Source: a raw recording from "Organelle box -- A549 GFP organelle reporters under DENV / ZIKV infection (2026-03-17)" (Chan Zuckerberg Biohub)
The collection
Live A549 human lung adenocarcinoma cells, each well carrying one GFP-tagged organelle marker, were imaged in 3D every 6 h on a spinning-disk confocal in two uninfected wells, a Dengue-infected well and a Zika-infected well. The NPM1 set has 18 uninfected, 9 Dengue and 8 Zika fields. Nobody picked this field for what it shows.

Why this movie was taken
It is an uninfected control, well A1. Left panel: GFP-tagged NPM1, a nucleolus marker, as the archive's maximum projection, which may not span the whole cell depth. Right panel: label-free phase of the same field, one plane, reconstructed from brightfield. There are 5 frames, at 0, 6, 12, 18 and 24 h after the first frame; scale 0.353 µm per pixel. GFP is reduced in size and shown at gamma 0.7 with fixed contrast, so the brightest parts can saturate. Bleaching, drift and focus are not corrected. With 6 h gaps, cells can move, divide or detach unseen. Fields of one well may overlap and are not independent replicates.

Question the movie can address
Without virus, what do the NPM1-GFP pattern, the nuclei and the cells look like over 24 h, as a baseline for the infected wells?

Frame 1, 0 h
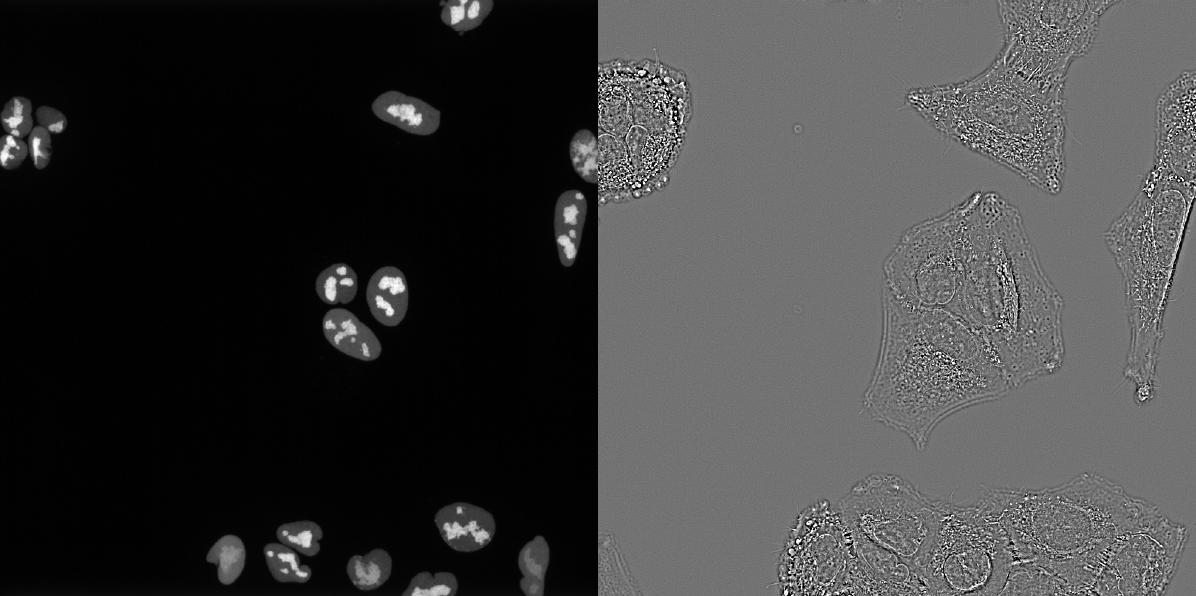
These A549 cells carry GFP on NPM1, a pentameric protein concentrated in the granular component of the nucleolus, where ribosomal subunits are assembled around rRNA made by RNA polymerase I. In other work, NPM1 condenses there through weak interactions with rRNA and basic proteins (PMC4786410) while exchanging with a nucleoplasmic pool. Blocking rRNA synthesis typically rounds up nucleoli or releases NPM1, and mitosis disperses it. Without virus, this field shows how much the pattern varies on its own, the baseline for judging Dengue and Zika.

The cells appear to be in interphase. NPM1 fills one to several lobed, irregular nucleoli per nucleus over a dimmer nucleoplasm with a sharp nuclear edge, a pattern consistent with active ribosome production, though rRNA synthesis is not measured. The differing nucleolar numbers probably reflect fusion of nucleoli formed at separate rDNA clusters. Some nuclei are already notched or budded. One at the outer margin of the lower group holds about 1.4 times the typical nucleoplasmic NPM1 and only about 0.6 times the nucleolar signal, so its NPM1 is probably partitioned differently, rather than its nucleoli simply being missed by the projection. Others nearby, and one beside the elongated cell, have merely dimmer nucleoli.

The cells spread in small islands with open substrate around them. One compact, rounded patch holds four small, crowded nuclei, either a tight colony or a multinucleated cell; phase does not clearly settle which.

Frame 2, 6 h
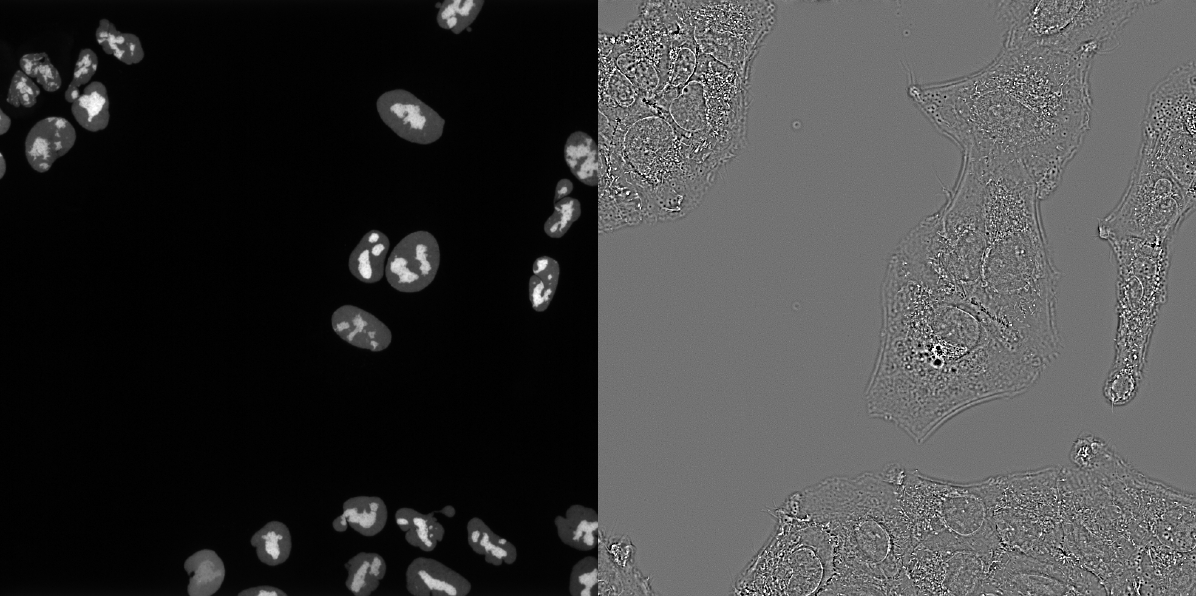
At least one pair of cells has just left mitosis. In the upper-left patch, two small neighbouring nuclei hold many fine NPM1 foci around their larger nucleoli, and faint NPM1 fills the cytoplasm around them. In other work, nucleolar proteins coat mitotic chromosomes, where prenucleolar bodies then form before nucleoli are rebuilt (PMC4032110); this pair fits that early G1 stage. The patch has spread into a broader group with more nuclei, so division probably contributes, which favours a colony over one multinucleated cell, though neighbours may have entered.

Two more divisions are probable. The elongated cell's single long nucleus is replaced by two smaller ones with a cell boundary between them in phase. In the lower island, a large nucleus of about 260 µm² is replaced by two lobed ones of roughly 145 µm² each. One of these is joined by a thin thread to a small NPM1-containing body, which could reflect chromosome missegregation or a nuclear envelope herniation. Both pairs already hold compact nucleoli; migration of neighbours remains possible.

The central trio keep similar nucleolar arrangements, while one nucleus enlarges, from growth or flattening. Nucleolar NPM1 dims in the lowest nucleus, next to newly prominent perinuclear vacuoles or granules; any link is unproven. The upper cell now contacts the central island.

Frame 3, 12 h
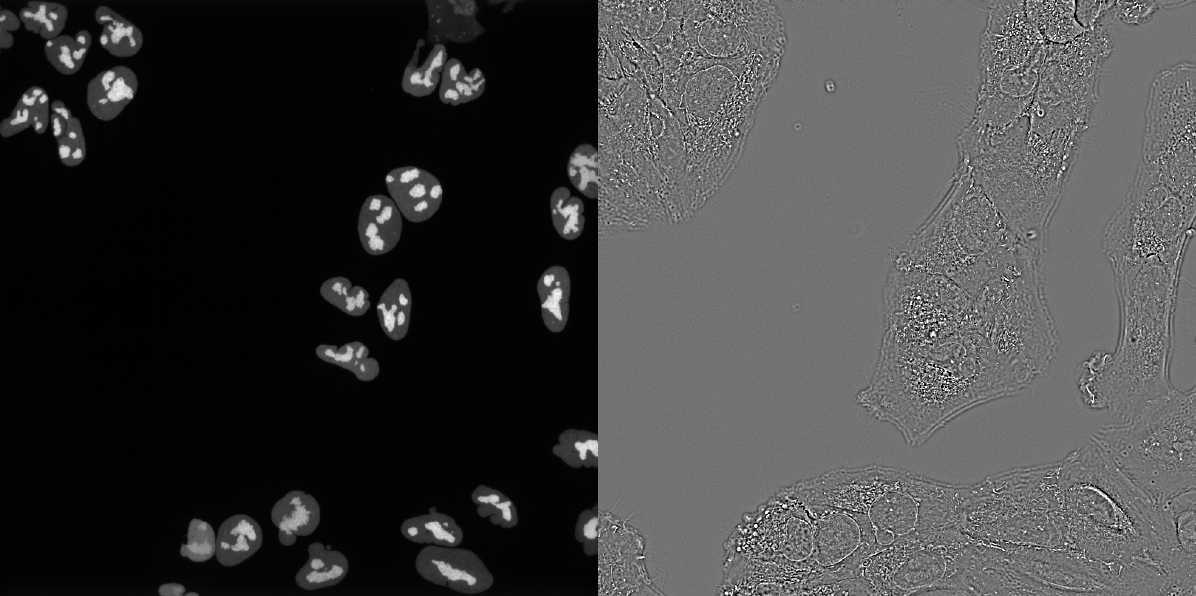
Division continues in and above the central island. The lowest central nucleus, with dim nucleoli at 6 h, appears replaced by two smaller, lobed nuclei, and the perinuclear granules beside it now lie in two clusters, as if shared between daughters. Its earlier dimming may therefore have preceded mitosis rather than signalled lasting nucleolar stress. Above, the upper cell's single large nucleus, about 290 µm² at 6 h, has probably given two lobed nuclei of about 160 to 175 µm² with a new cell boundary between them in phase. Both pairs already hold bright nucleoli, so reassembly, if they are daughters, fits within 6 h. Two large, smooth nuclei between the pairs have full-sized nucleoli and look like interphase cells that have moved or grown; their origin is unclear.

Beyond the upper pair, a cell cut by the field edge holds dim NPM1 throughout its cytoplasm, with bright cytoplasmic foci and a granular nucleus lacking distinct nucleoli. A second dim cell lies beside it. This fits sister cells at the very end of mitosis, re-forming nuclei and reimporting NPM1, more than cell damage. The bright nucleus there at 6 h may have been the mother. The fine foci in the upper-left group have resolved into large nucleoli.

In the elongated group, the nucleus with a nearly separate lobe is now more compact and notched, suggesting reversible deformation. Its lower cell has spread and apparently touches the lower island.

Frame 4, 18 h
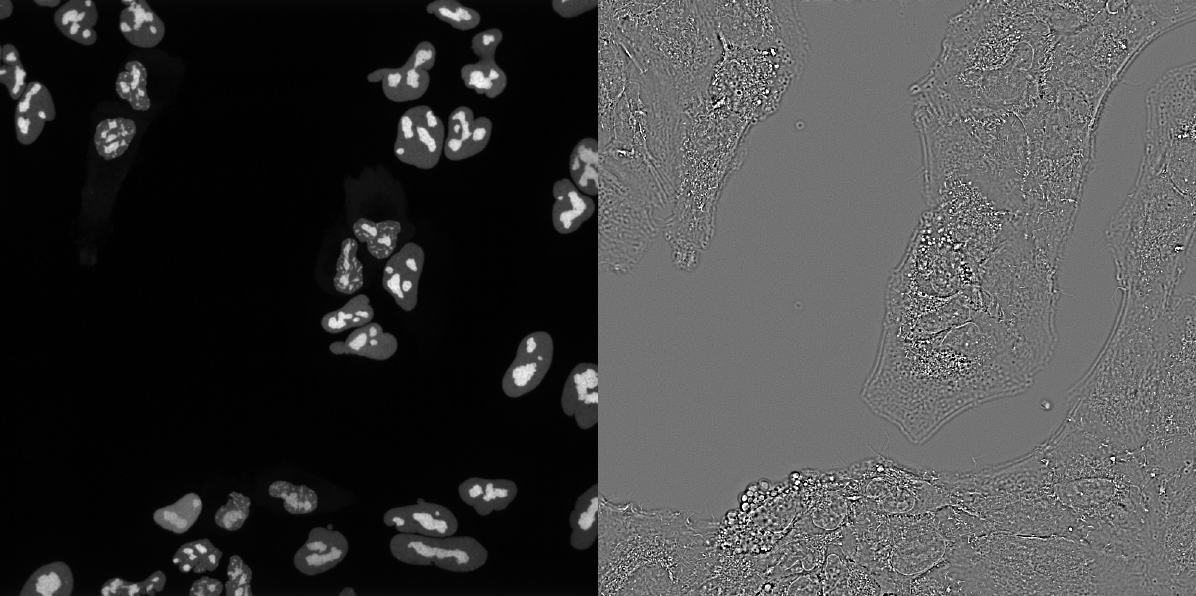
Several cells have probably just left mitosis and are rebuilding their nucleoli, more than at any earlier frame. Paired nuclei in the upper-left and central islands hold NPM1 in many small foci around larger bodies, with faint NPM1 in the surrounding cytoplasm. Similar speckled nuclei lie in the lower island, two of them in cells that also show the cytoplasmic haze. As in the 6 h pair, the foci fit early G1, when prenucleolar bodies feed nucleoli re-forming at active rDNA while cytoplasmic NPM1 is reimported; stress-induced dispersal is less likely given the pairing and the cytoplasmic signal.

The central speckled pair may have come from one of the two large nuclei seen nearby at 12 h. Near the place of the dim upper cell, a nucleus with full nucleoli now lies at the field edge, as expected if that cell completed nuclear reassembly, though the lineage cannot be traced.

At the lower island's edge, the nucleus with raised nucleoplasmic NPM1 and weak nucleolar contrast persists, and two nucleoli are still distinct in it. The vesicles or blebs that lined its cell at 0 h and 12 h are now larger and more numerous. This may be stress, incomplete spreading or debris lying on the cell, and it occurs without virus.

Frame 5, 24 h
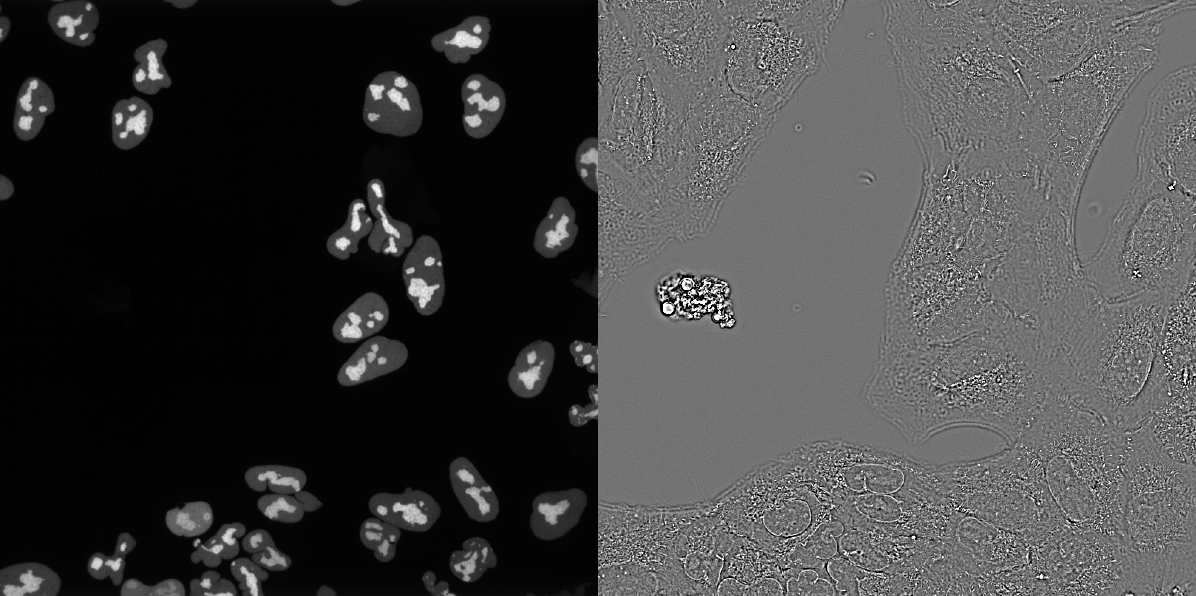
The cells that were speckled at 18 h have largely rebuilt their nucleoli. In the upper-left and central pairs, the small NPM1 foci have given way to a few large bodies; cytoplasmic NPM1 has gone from the upper-left pair and fallen to under half around the central one, supporting early G1 reassembly over stress. The central daughters remain deeply lobed, with nucleoli stretched along the lobes, whereas the lower nucleus beneath them has lost its bud and rounded out. Two small lobed nuclei at the right edge, one clearly speckled, are probably a new postmitotic pair, and a few foci also mark a nucleus in the lower island.

The poorly contrasted nucleus in the lower island persists with a smooth outline and distinct, if weak, nucleoli, while the large vesicles around it are gone and its cell lies flatter. That cell has therefore not died. A vesicular clump, about 30 µm long and without a clear NPM1-positive nucleus, now lies in the open gap and is probably a dead cell. It may have detached from elsewhere and settled there; whether it relates to those vesicles cannot be told.

The central and lower islands now meet around a small remaining opening. The uninfected baseline thus includes probable divisions, transient speckling, lobed nuclei and occasional death.

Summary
NPM1 condenses in the granular component of nucleoli, where ribosomal subunits are assembled, and exchanges with a nucleoplasmic pool. In other work, it disperses at mitosis and returns to nucleoli in early G1. At 0 h, these uninfected A549 cells mostly hold bright, irregular nucleoli and form small islands; some nuclei are already budded. By 6 h, the elongated cell and one in the lower island have probably divided, and an upper-left pair carries fine NPM1 foci with cytoplasmic haze, fitting early G1. At 12 h, those foci have resolved, the upper cell and the lowest central cell have probably divided, and a cell at the field edge shows dim cytoplasmic NPM1 around a granular nucleus, fitting mitotic exit. At 18 h, paired nuclei in the upper-left and central islands and several lower ones are speckled. By 24 h, the traced pairs hold fewer, larger nucleoli and little cytoplasmic signal. The visible nuclei roughly double, from about 18 to nearly 40, through probable division plus movement into view. The islands spread and join, while a vesicular clump, probably a dead cell, appears in the gap.

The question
The movie answers this partly. Without virus, most nuclei keep compact, lobed nucleoli over dimmer nucleoplasm in every frame, at a steady nucleolar contrast, although their number and shape vary. Lobed or budded nuclei appear in all frames, and cells spread throughout. Speckled NPM1 with cytoplasmic haze appears at 6 h and more widely at 18 h, and resolves in the traced pairs by the next frame, so similar patterns in infected wells need not be viral. Dim cytoplasmic NPM1 marks a cell probably leaving mitosis, and death probably occurs by 24 h. Two other uninfected fields, one from each well, also show transient speckled pairs, lobed nuclei and dim cells at mitotic exit. Divisions are inferred across 6 h gaps, lineages are uncertain, and rRNA synthesis is unmeasured. Baseline rates need all the uninfected fields.

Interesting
1. A nucleus with weak nucleolar contrast sits at the lower island's edge in all five frames, probably the same cell. It holds about 1.4 to 2 times the typical nucleoplasmic NPM1 as well as weaker nucleoli, so NPM1 is probably partitioned differently, from low ribosome production, arrest or chronic stress, rather than missed by the projection. Moderate confidence that it persists, low on cause. Test with full z-stacks, 5-ethynyl uridine labelling and cell-cycle reporters.

2. The central daughters go from speckled at 18 h to deeply lobed at 24 h, with nucleoli stretched along the lobes. Nuclear envelope reassembly or cytoskeletal force might shape both. The shape is clear, the cause speculative. Test with lamin and chromatin markers imaged every few minutes, with and without actomyosin inhibition.

3. Dense granules in phase surround the speckled pair at 6 h and several speckled nuclei at 18 h, but not all of them, and they are less marked around the traced pairs at 24 h. Organelles may cluster around division, or incompletely respread cells may simply be thicker. Low to moderate confidence in the association. Test with lysosome and lipid-droplet dyes, cell-height measurements and frequent imaging through mitosis.

